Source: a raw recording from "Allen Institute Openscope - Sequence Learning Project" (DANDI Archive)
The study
Head-fixed mice on a running wheel passively watch three 2 s natural movie clips (A, B, C) while a multi-plane two-photon microscope images four visual cortical areas at two depths each. It asks whether cortical neurons come to predict a learned sequence, and whether this is common to several areas.

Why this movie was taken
It is one recording of many, not chosen for its content, from a training session (fixed order A-B-C, repeats 431-441 of 500, 43 min in; one earlier training session). Awake male mouse 683238, 101 days old, Cux2-CreERT2;Camk2a-tTA;Ai93(TITL-GCaMP6f): GCaMP6f in upper-layer excitatory neurons brightens when a cell fires. Anteromedial visual cortex (AM), 271 µm deep. Left: fluorescence, fixed contrast. Right: same field as dF/F against each pixel's median in this clip, black 0% to white +70%; decreases are not shown, and flickering speckle is noise. 142 frames, 0-59.32 s, about 0.42 s apart, each averaging 4 raw frames, smoothed; motion-corrected by the authors, bleaching uncorrected. Pixels 1.19 µm. Clips run back to back: C from 0.7 s, A from 2.7 s, B from 4.7 s, each recurring about every 6 s; B is already on at 0 s. Recorded running speed is 0 cm/s throughout. The picture may be rotated or mirrored.

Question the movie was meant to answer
Which cells, if any, change in brightness, when, and does any change relate to the clips or their order?

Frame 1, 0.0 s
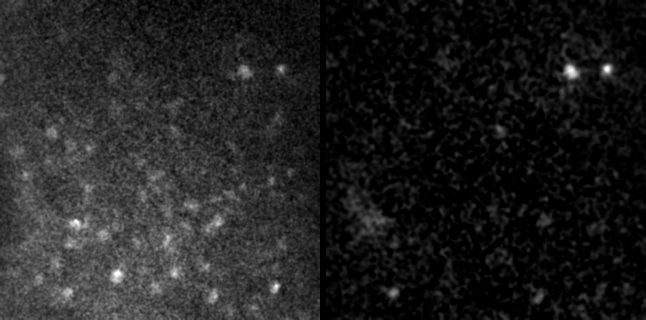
This plane of anteromedial visual cortex holds Cux2-lineage excitatory neurons, probably deep layer 2/3 or near layer 4 at 271 µm, embedded in a mesh of their own dendrites and axons. When one of these pyramidal cells spikes, calcium enters through voltage-gated channels and binds GCaMP6f. In other work the indicator brightens within tens to hundreds of milliseconds and fades over roughly a second, so each transient reports a recent burst rather than single spikes. AM receives input from primary visual cortex and other higher areas, and the experiment asks whether training on A-B-C makes its cells anticipate the next clip.

The mouse is stationary with clip B already playing, and the network is firing sparsely. Dozens of somata show dim resting fluorescence, but only two neighbouring cells stand far above their own medians, with a few others weakly raised. Several of the brightest somata barely register in dF/F, so their brightness probably reflects indicator level or resting calcium rather than current firing. A diffuse patch on one flank is also slightly raised, possibly neuropil activity or out-of-focus cells. Whether the active pair is responding to B, or firing spontaneously, can only be judged from later repeats.

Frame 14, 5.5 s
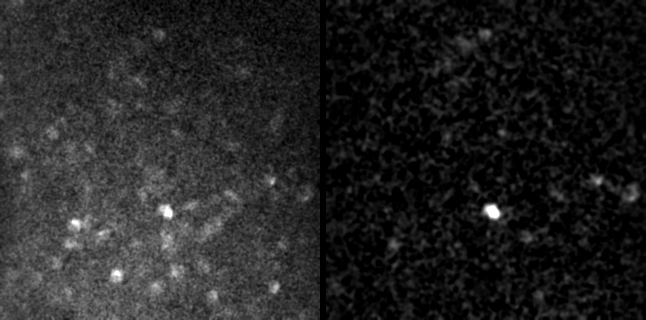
Activity passes between a few cells rather than sweeping the population, so AM is firing sparsely while the movie clips change. Of the opening pair, one cell is back near baseline by 0.8 s, but its neighbour brightens further around the B-to-C change and then fades over about 3 s. That is slow for GCaMP6f after a single brief burst, so this cell probably kept firing into C. The diffuse flank patch also fades by 1.7 s, so it was transient activity, perhaps in neuropil.

Different cells follow: one at the field's edge during C, one on the flank and a weaker one during A, another near an edge that passes +70% at 4.2 s, 1.5 s into A, and now a central cell, strongly, 0.8 s into B. Most steadily bright somata stay steady, as expected if their brightness reflects indicator level, but one rises by about a quarter at 5.0 s, so a bright resting soma can still be firing.

The opening pair is not yet active in this B, but 0 s fell about 1.3 s into its clip, so the fair comparison comes near 6 s. One pass cannot separate clip responses from spontaneous firing.

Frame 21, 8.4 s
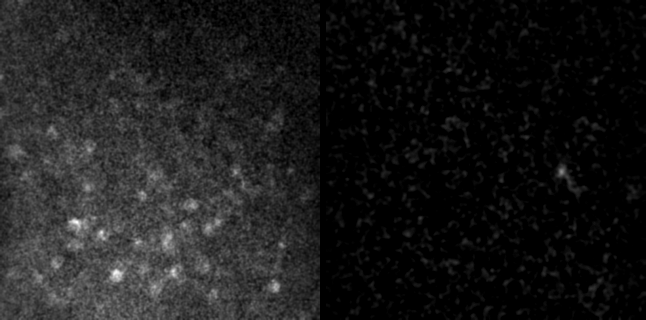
AM keeps firing as brief, staggered bursts in single cells, and late in C the plane falls almost quiet. The central cell that was strong at 5.5 s is clearly weaker by 5.9 s and near baseline by 6.7 s, the decay expected once a short burst ends. A cell at the flank edge behaves differently. It climbs through late B, stays bright from 6.3 to 6.7 s across the switch to C, and fades by 8.4 s, so it probably fired for longer. Its rise begins before C appears, so C cannot have triggered it; a response to late B, anticipation or spontaneous firing remain possible.

Another cell is active only at 5.9-6.3 s, one more at 7.6 s, and a weak one at 8.0-8.4 s with a faint streak that may be its dendrite. The opening pair's joint activity does not recur near 6 s, which weakens a reliable B response. The field is also slightly dimmer at 8.4 s, perhaps from quieter neuropil or slight axial movement.

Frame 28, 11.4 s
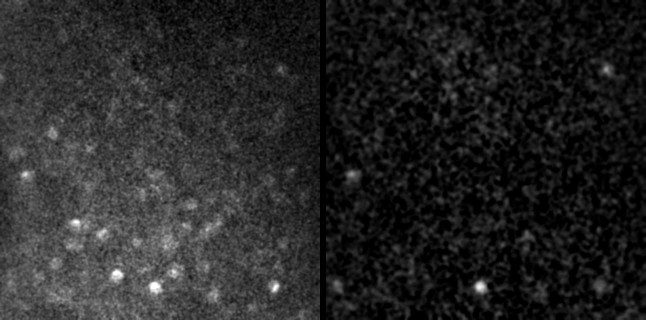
AM's near-quiet in late C ends as several excitatory cells are recruited during clip A, mostly one after another. One cell is weakly raised at 8.8 s only, too early in A to assign to it. By 9.3 s three cells along the field's middle are modestly active. One of them has nearly gone by 10.1 s while another strengthens, then fades through 10.9 s.

One of the strongest responses so far comes from a lower cell that was dim at 9.3 s and had fired moderately in late B at 5.9-6.3 s. It is bright by 10.1 s, exceeds +70% at 10.5-10.9 s and is fading at 11.4 s, suggesting a sustained or high-rate burst. It starts before B begins at 10.7 s, so B cannot have started it; A's content, anticipation of B or spontaneous firing all remain possible, though its earlier burst in B argues against a response to A alone. The cell near the edge that fired late in A at 4.2 s stays silent at this phase. A cell at another edge is strong at 9.7-10.1 s and fades slowly into B. The equivalent phase, 16.1-16.9 s, will test these.

The dimming at 8.4 s reverses by 8.8 s, so it was no lasting change in neuropil.

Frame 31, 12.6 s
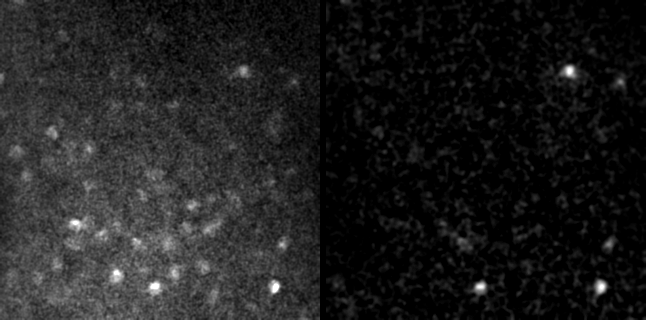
During the middle and end of B, AM again recruits excitatory cells in staggered bursts, now with three strong and partly overlapping. The lower cell of late A, fading at 11.4 s, exceeds +70% again at 11.8-12.2 s and has weakened by 12.6 s, so it probably fired a second burst, this time in B. A well-separated cell jumps from barely raised to beyond +70% at 11.8 s, holds through 12.2 s and then starts to decline. A third, in the opposite half of the field, is silent at 11.8 s but strong at 12.2 and 12.6 s, a sharp onset 1.1-1.5 s into B. It is the longer-lasting cell of the opening pair, and its partner is moderately active at 11.8 s. Both thus return in B, near the phase at which they fired at 0 s, although neither did near 6 s. Since C starts at 12.7 s, C cannot have triggered them; late B content, anticipation or spontaneous firing could.

A flank cell falls to near baseline by 11.8 s, and two weak cells appear only at 12.6 s. Staggered onsets argue against one shared drive, such as arousal, and 17.8-18.6 s offers the next comparison.

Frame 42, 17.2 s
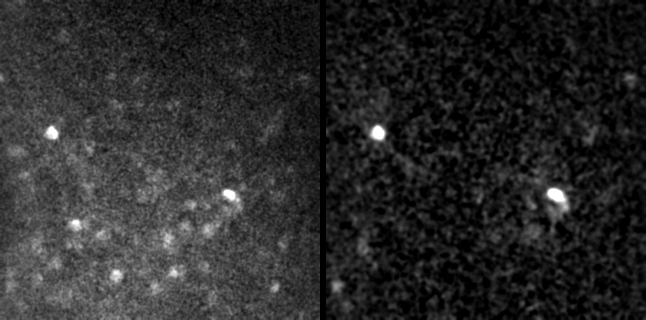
AM's sparse firing thins to near silence around the C-to-A switch, then two widely separated excitatory cells burst strongly as B begins. Most B-phase activity decays first: the lower cell that burst twice is near baseline by 13.5 s, while another stays bright to 13.9 s and fades by 15.6 s, suggesting prolonged firing. A cell at the flank goes from unraised at 12.6 s to beyond +70% at 13.5 s, an onset compatible with C, and has faded by 15.1 s. Another cell is raised only at 13.9-14.3 s. From 14.7 to 15.6 s almost no cell is active; this overlaps the phase of the lull at 8.0-8.8 s, so quiet around this switch may recur.

At 16.0-16.8 s one flank cell is active, but the earlier A-phase cells do not recur. Of the final two, the central cell is weakly raised at 16.8 s, just as B starts, and exceeds +70% at 17.2 s; the other is unraised at 16.8 s, so its onset falls in early B. One has a raised tail, probably a dendrite or neighbour. The faint field-wide rise also came early in B at 5.5 and 11.8 s. It reaches the dimmest areas, so neuropil driven by B or stray screen light would fit better than axial movement.

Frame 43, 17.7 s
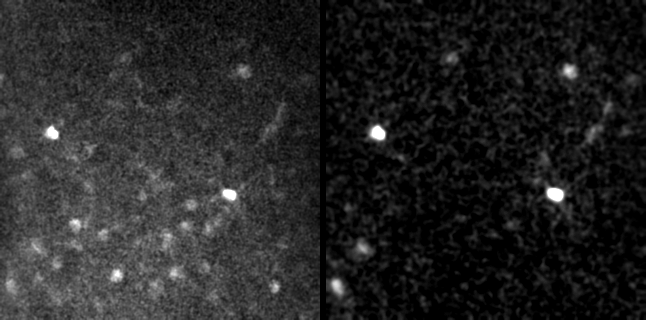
About 1 s into clip B, AM is recruiting more excitatory cells while the two strong bursts persist. Both of those somata still exceed +70%, so the display cannot show whether they are still rising. Persistence over 0.4 s fits either continued firing or GCaMP6f's slow decay.

A distant cell, unraised at 17.2 s, is now clearly active. It is the longer-lasting cell of the opening pair, which also fired in late B at 12.2 s, so a response to B becomes more plausible, although it starts earlier in the clip this time and missed the B near 6 s. A weaker cell appears in the same half of the field, and two more on the opposite flank strengthen, having been only faint before. These onsets fall within B and are compatible with its content, but spontaneous firing is not excluded.

A thin, elongated process, barely raised at 17.2 s, brightens along its length. It is probably a dendrite, perhaps of a neuron whose soma lies out of plane, as it joins no active soma here. The raised tail beside one strong cell has nearly vanished while its soma stays bright. Calcium may clear faster from a thin dendrite, but a briefly active neighbour or slight axial movement would also fit. The field-wide haze has eased too.

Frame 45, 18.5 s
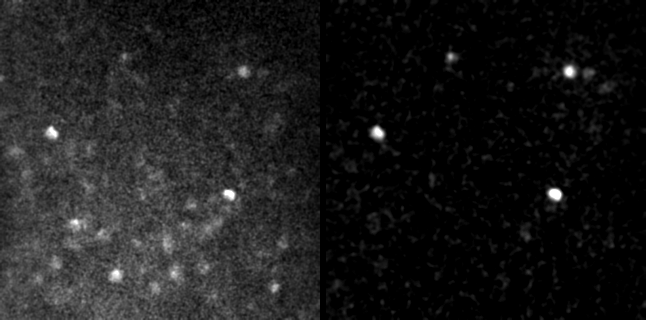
AM's B-phase activity narrows in late B as some excitatory cells fall silent while others stay active. Of the cells recruited by 17.7 s, the flank pair is the first to go: both fade sharply by 18.1 s and are near baseline by 18.5 s, as expected for short bursts with GCaMP6f's fast decay. The distant cell of the opening pair instead climbs beyond +70% at 18.1 s and is strong but declining at 18.5 s, so it probably fired for longer, while a weak neighbour appears beside it and begins to fade. This is its third late-B activity in four B clips, at 0, 12.2 and now 18.1 s, which supports a response to B that sometimes fails. The fainter cell in that half is clearer at 18.5 s.

The two strong bursts persist, but the flank one has begun to shrink and dim, suggesting its firing has slowed or stopped.

The thin process is lost within 0.4 s, compatible with rapid dendritic calcium clearance. The field also dims, but slight axial movement cannot easily explain the distant cell's rise.

No strong lower-field cell recurs at this phase, weakening a reliable late-B response there. C begins only at about 18.8 s, so it triggered none of this.

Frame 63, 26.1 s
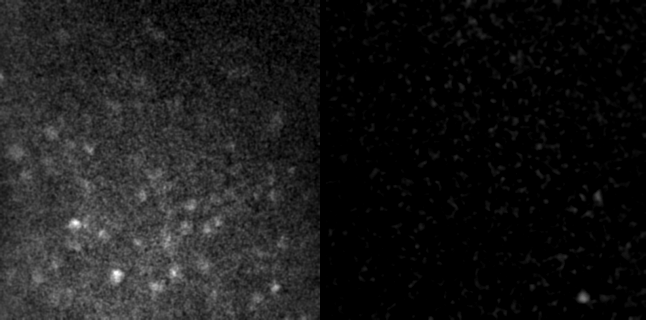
AM's late-B bursts die away during clip C, and a few separate bursts then break long lulls. By 19.8 s the strong flank cell is near baseline and the other strong soma is only weakly raised, as expected once firing stops and GCaMP6f releases calcium. The distant cell declines more slowly, leaving a trace at 20.2 s. At 19.4 s, 0.6 s into C, the flank cell that burst in early C at 13.5 s is strong again. The same delay in successive cycles makes a response to C's opening plausible. A cell beside the fading central soma follows at 20.2 s.

The plane is nearly silent at 21.0 s, around the C-to-A switch. At 22.3 s, 1.6 s into A, the cell near the edge that fired at 4.2 s exceeds +70% again at nearly the same delay. It skipped the two A clips between, so late A content or anticipation of B could drive it only unreliably. A lower cell follows, peaking at 22.7 s.

At 23.6 s the near-edge cell is almost back to baseline, and the two cells strong at the same B phase at 17.7 s are silent. No cell is clearly active from 24.0 to 25.2 s, which further weakens a dependable late-B response. By 26.1 s, in C, one cell is modestly active.

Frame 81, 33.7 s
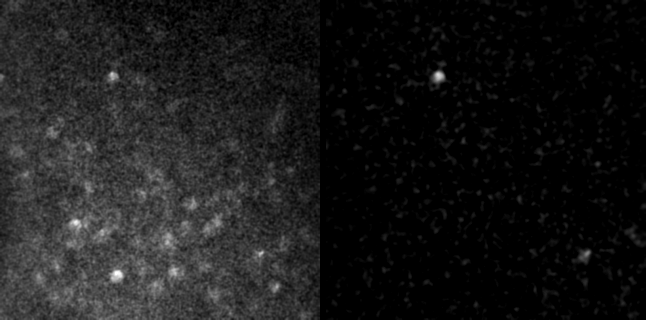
AM keeps recruiting excitatory cells as separate bursts, some of them repeating the phase of earlier bursts. A cell in the half away from the bright lower somata starts in late C at 26.5 s, exceeds +70% at 26.9 s and is modest by 27.3 s, so A did not start it. The flank cell of 16.0-16.8 s is strong again at 28.2 s, 1.4 s into A, while the near-edge cell of 4.2 and 22.3 s is only weakly raised. A lower cell then passes +70% by 28.6 s and is faint by 29.9 s, indicating intense but short firing; it also fired in the last part of A and the switch at 22.3-22.7 s. Some cells thus return in late A. They start before B at about 28.8 s, so B cannot have triggered them; late A content, anticipation or spontaneous firing remain possible.

An edge cell, moderate in late A, is strong 1.1 s into B and nearly gone by 31.1 s. A distant cell likewise begins weakly in B and is strong at 31.1 s, early in C, so C did not start its activity. Two cells burst later in C, at 31.6-32.4 s; one was active at a similar point in C at 20.2 s. AM is nearly silent at 33.2 s, just after the C-to-A switch, before one cell rises at 33.7 s.

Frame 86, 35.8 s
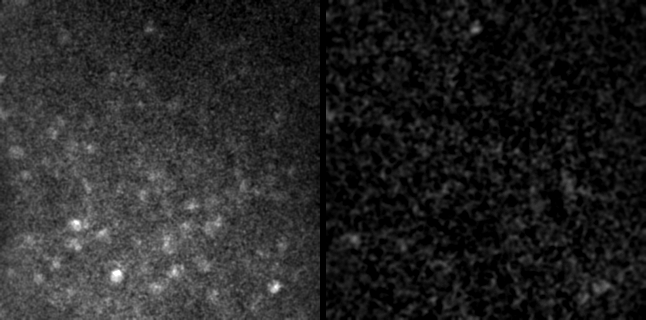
AM passes through a short chain of separate bursts around the A-to-B change, then falls nearly silent early in B. The cell active at 33.7 s strengthens by 34.1 s, stays bright through 34.5 s and has gone by 35.3 s, suggesting about a second of firing. A second cell is strong at 34.5 s only and a third mainly at 34.9 s, each near baseline within about 0.4 s. Such fast loss suggests very short bursts, though slight axial movement could contribute. A weaker cell spans both times.

The second cell precedes B, which starts near 34.8 s, so B did not trigger it. The third appears at the switch, too close to assign to either clip. Late A has now contained bursts in several passes, hinting at a phase-linked rise in activity, but the near-edge cell of 4.2 and 22.3 s is silent this time.

At 35.8 s, 1.0 s into B, only a few cells are weakly raised, unlike the strong firing at 17.7 s. This further weakens a reliable early-B response of somata. The faint field-wide rise nevertheless returns early in B, as in previous cycles. Neuropil can follow a visual stimulus more reliably than single somata do in V1 (PMC5519560), but the rise reaches dim areas too, so stray screen light is also possible.

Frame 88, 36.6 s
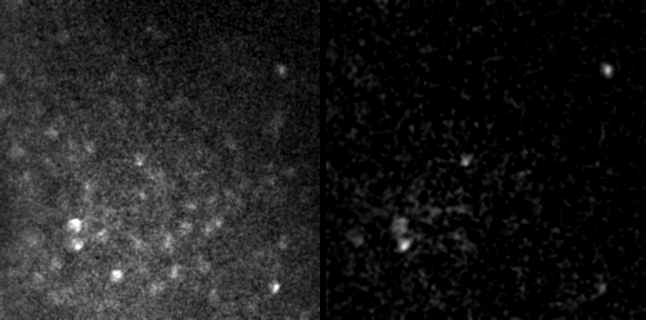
AM leaves its early-B quiet as excitatory cells begin separate bursts in late B, first two near the centre and then a different set. By 36.2 s both central cells have risen from baseline. One is almost gone 0.4 s later while the other fades more slowly, suggesting a very short burst and a somewhat longer one. By 36.6 s a cell near the far edge and one of two adjacent lower somata are newly strong. The far-edge cell is the shorter-lived one of the opening pair, which was active in B at 0 and 11.8 s too; its partner stays silent. The adjacent soma, already bright at rest, is moderately raised too, so its brightness does not preclude firing, although slight axial movement could contribute as the field dims.

C starts only around 36.8 s, so it is unlikely to have triggered these onsets; late B content, anticipation or spontaneous firing remain possible. Late B was also active at 12.6 and 18.5 s but quiet at 24.8 s, and no strong lower-field cell was seen at 18.5 s, so a reliable response in this lower pair is unsupported.

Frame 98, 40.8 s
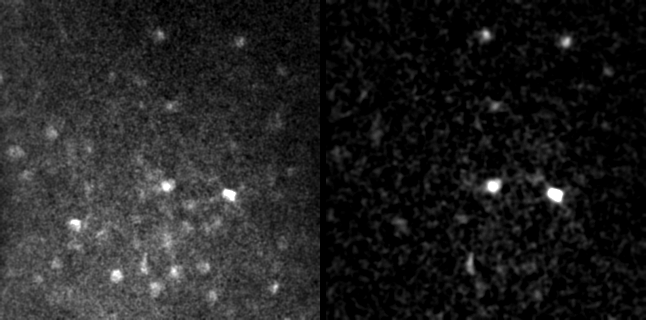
AM again passes from near silence at the C-to-A switch to strong firing around the A-to-B switch. One distant excitatory cell exceeds +70% at 37.0 s, as C begins, and fades through 37.9 s; it was silent at 36.6 s, so either side of the switch could have started it. The plane is almost quiet at 38.7-39.1 s, as near this phase in earlier cycles.

During A, the resting-bright soma of the lower pair is modestly active at 39.5-40.0 s and then fades. At 40.4 s, 1.6 s into A, the near-edge cell of 4.2 and 22.3 s exceeds +70% a third time at the same delay, and is already fading at 40.8 s, so B did not start it. A lower cell and the cell of 26.9 s are strong with it. Such timing makes late A content or anticipation of B likelier than spontaneous firing for the near-edge cell.

Two cells near the centre, at most faint at 40.4 s, exceed +70% by 40.8 s, and a thin process, probably a dendrite, brightens too. One is the central soma of 17.2 s, again close to the start of B. Their onset coincides with B's, near 40.8 s, so it cannot be assigned to either clip.

Two distant cells flicker on and off, partly in alternation, suggesting repeated short bursts, though slight axial movement could contribute.

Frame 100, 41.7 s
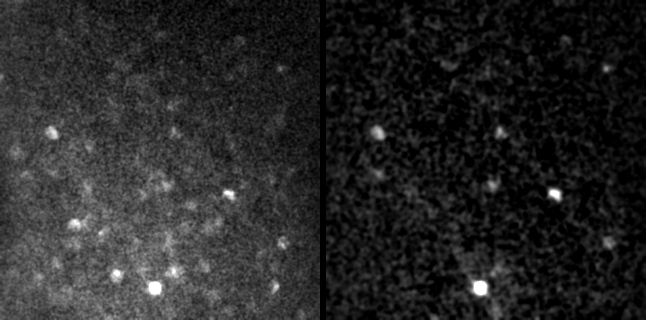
About 1 s into clip B, AM hands its activity from cells that began firing around the A-to-B switch to a new, mostly separate set of excitatory cells. Of the two central somata, one drops sharply by 41.2 s and leaves only a weak residue, as expected after a short burst. The other, the soma strong at 17.2 s, still exceeds +70% at 41.7 s over a slightly smaller area, so it probably fired longer or more intensely. The distant pair fades in turn, and the thin process is lost within 0.4 s, again fitting fast dendritic clearance or slight axial movement.

A lower soma near baseline at 41.2 s passes +70% by 41.7 s, a sharp onset too large and local for movement alone. It is the soma that burst in late A and again in B at 11.8-12.2 s. Faint haze beside it may be its own dendrites or neuropil. The flank cell of 17.2 s rises moderately, so that pair is active together in B again, and several others rise weakly. These onsets fall within B, so its content could drive them, but the near-quiet at this phase at 23.6 and 35.8 s shows that any such response often fails.

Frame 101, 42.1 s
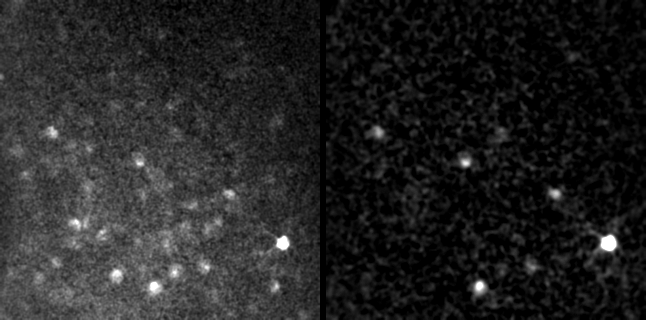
About 1.4 s into clip B, AM's activity shifts again, and an excitatory cell near the flank begins one of the clip's strongest bursts. Only weakly raised at 41.7 s, its soma now exceeds +70%, and thin processes extending from it brighten too. These are probably its proximal dendrites, where back-propagating spikes could open calcium channels. Attached dendrites brightening together with the soma fit intense firing better than axial movement, although some out-of-focus glow may enlarge the soma.

A cell nearer the centre rises from baseline to moderate activity, as it did at the same phase of B at 36.2 s, and a lower one is weakly recruited. Meanwhile the lower soma that peaked at 41.7 s and the longer-lasting central soma both decline, so their firing has probably slowed or stopped; the haze beside the lower one is gone. C starts only around 42.8 s, so it cannot have caused these onsets. B's content, anticipation or spontaneous firing remain possible, and the flank cell's behaviour near 48.1 s will help.

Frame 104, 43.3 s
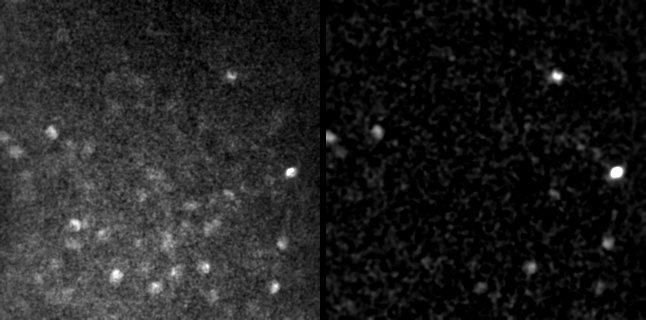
AM's late-B bursts die away as C begins, and within about 0.6 s of C a new set of excitatory cells takes over. The intense flank soma still exceeds +70% at 42.5 s, shrinks by 42.9 s and is only weakly raised at 43.3 s, so its firing probably stopped near the switch. Its dendrites are mostly lost by 42.5 s, before the soma, as thin processes that clear calcium quickly would be. The central and lower cells reach near baseline, while two weaker lower cells peak at 42.9 s, one of them only briefly.

Two well-separated cells, silent at 42.9 s, are strong at 43.3 s, the one on the flank beyond +70%; a third at the opposite edge also strengthens. Unlike most earlier strong onsets, these follow C's start near 42.8 s. The flank cell is the one that burst 0.6-0.7 s into C at 13.5 and 19.4 s and has been quiet otherwise, so C's opening probably drives it, although it stayed silent in the three C clips between. The other was strong just after C began at 31.1 s, though it had started weakly in B then. The phase near 49.3 s will test recurrence.

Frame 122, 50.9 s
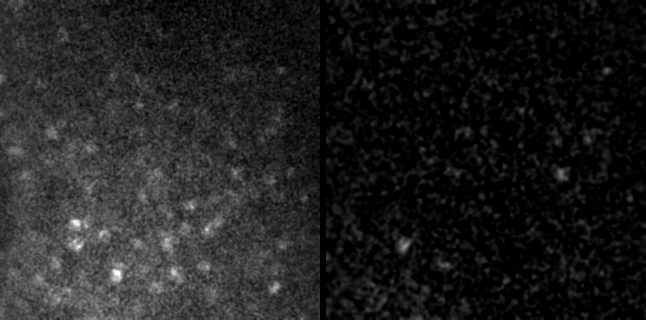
AM again falls almost silent around the C-to-A switch, at 45.0-45.9 s, then fires strongly from late A into B before thinning out. The two strong C-phase cells are only weakly raised by 44.6 s, as expected once their bursts ended.

At 46.3 s, 1.5 s into A, the near-edge cell of 4.2, 22.3 and 40.4 s more than doubles its fluorescence, its largest response so far, and stays bright through 47.1 s. At 46.7 s, as B is about to begin, the flank cell of late A at 16.4 and 28.2 s returns and a lower cell brightens, passing +70% by 47.1 s. Another lower cell is strong by 47.1 s and fades by 48.4 s. The returning cells strengthen the link to late A, without separating A's content from anticipation of B.

Both planned tests fail: no intense flank burst recurs near 48.1 s, nor the strong early-C pair near 49.3 s, so those responses are unreliable at best. The flank soma that was strong at 17.2 s is moderately active from 48.0 s and exceeds +70% at 49.2 s, 0.4 s into C, so C may have boosted its activity but did not start it. At 50.9 s, as A begins, two other cells are modestly raised.

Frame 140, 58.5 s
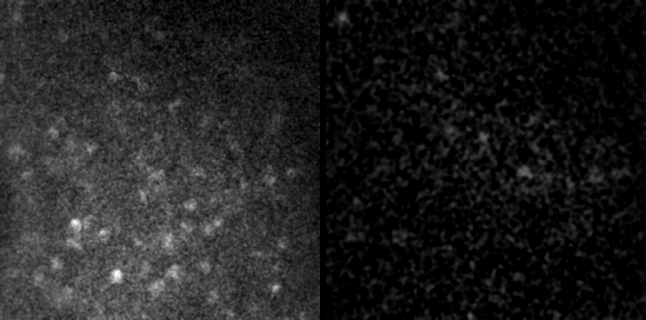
AM's excitatory cells repeat a strong burst late in clip A, then stay mostly quiet, with only isolated activity through the next cycle. At 52.2 s, about 1.4 s into A, the near-edge cell of 4.2, 22.3, 40.4 and 46.3 s is strong again and exceeds +70% by 52.6 s, while two other cells are more weakly raised. B begins only near 52.8 s, so it cannot have triggered this burst. By 53.4 s only a residue remains, as expected if firing stopped and GCaMP6f released its calcium.

Another edge cell is active near the B-to-C switch, and the plane is almost silent at 56.0 s in C, apart from a small source at the margin, and through the C-to-A switch. A flank cell fires modestly early in A, but at 58.5 s, just before B, the near-edge cell is silent and only weak cells and faint haze appear.

Across ten A clips, the near-edge cell fired strongly in five and weakly in one, each time starting about 1.2-1.6 s into A, with no separate burst elsewhere in the cycle. Such regularity is very unlikely by chance, so this is a clip-locked response that often fails. Because B always follows A, it could reflect A's late content or anticipation of B.

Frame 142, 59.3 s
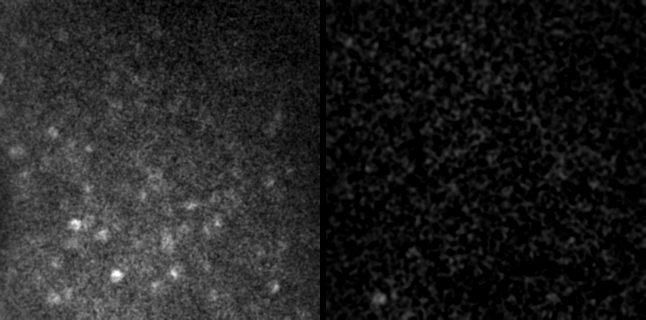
AM crosses its final recorded A-to-B switch, near 58.8 s, almost without firing. The weak cells of 58.5 s are back near baseline by 58.9 s, as expected after very small bursts, though slight axial movement could contribute. A different cell near the field's edge is modestly active at 58.9 s and leaves only a trace 0.4 s later. By 59.3 s one lower soma, unraised at 58.9 s, shows a modest local rise. Its onset falls within B, so B's opening could drive it, but the clip ends before any repeat could test this. The faint field-wide rise returns early in B even while somata are quiet.

The resting-bright somata hold steady while the dF/F map is nearly empty, so the quiet reflects little detectable firing rather than lost signal. The near-silence contrasts with the strong firing at 17.2, 40.8 and 47.1 s, and the near-edge cell that fired late in five earlier A clips stays silent. Activity around this switch is therefore not dependable on every pass, even where single cells keep consistent timing when they do fire.

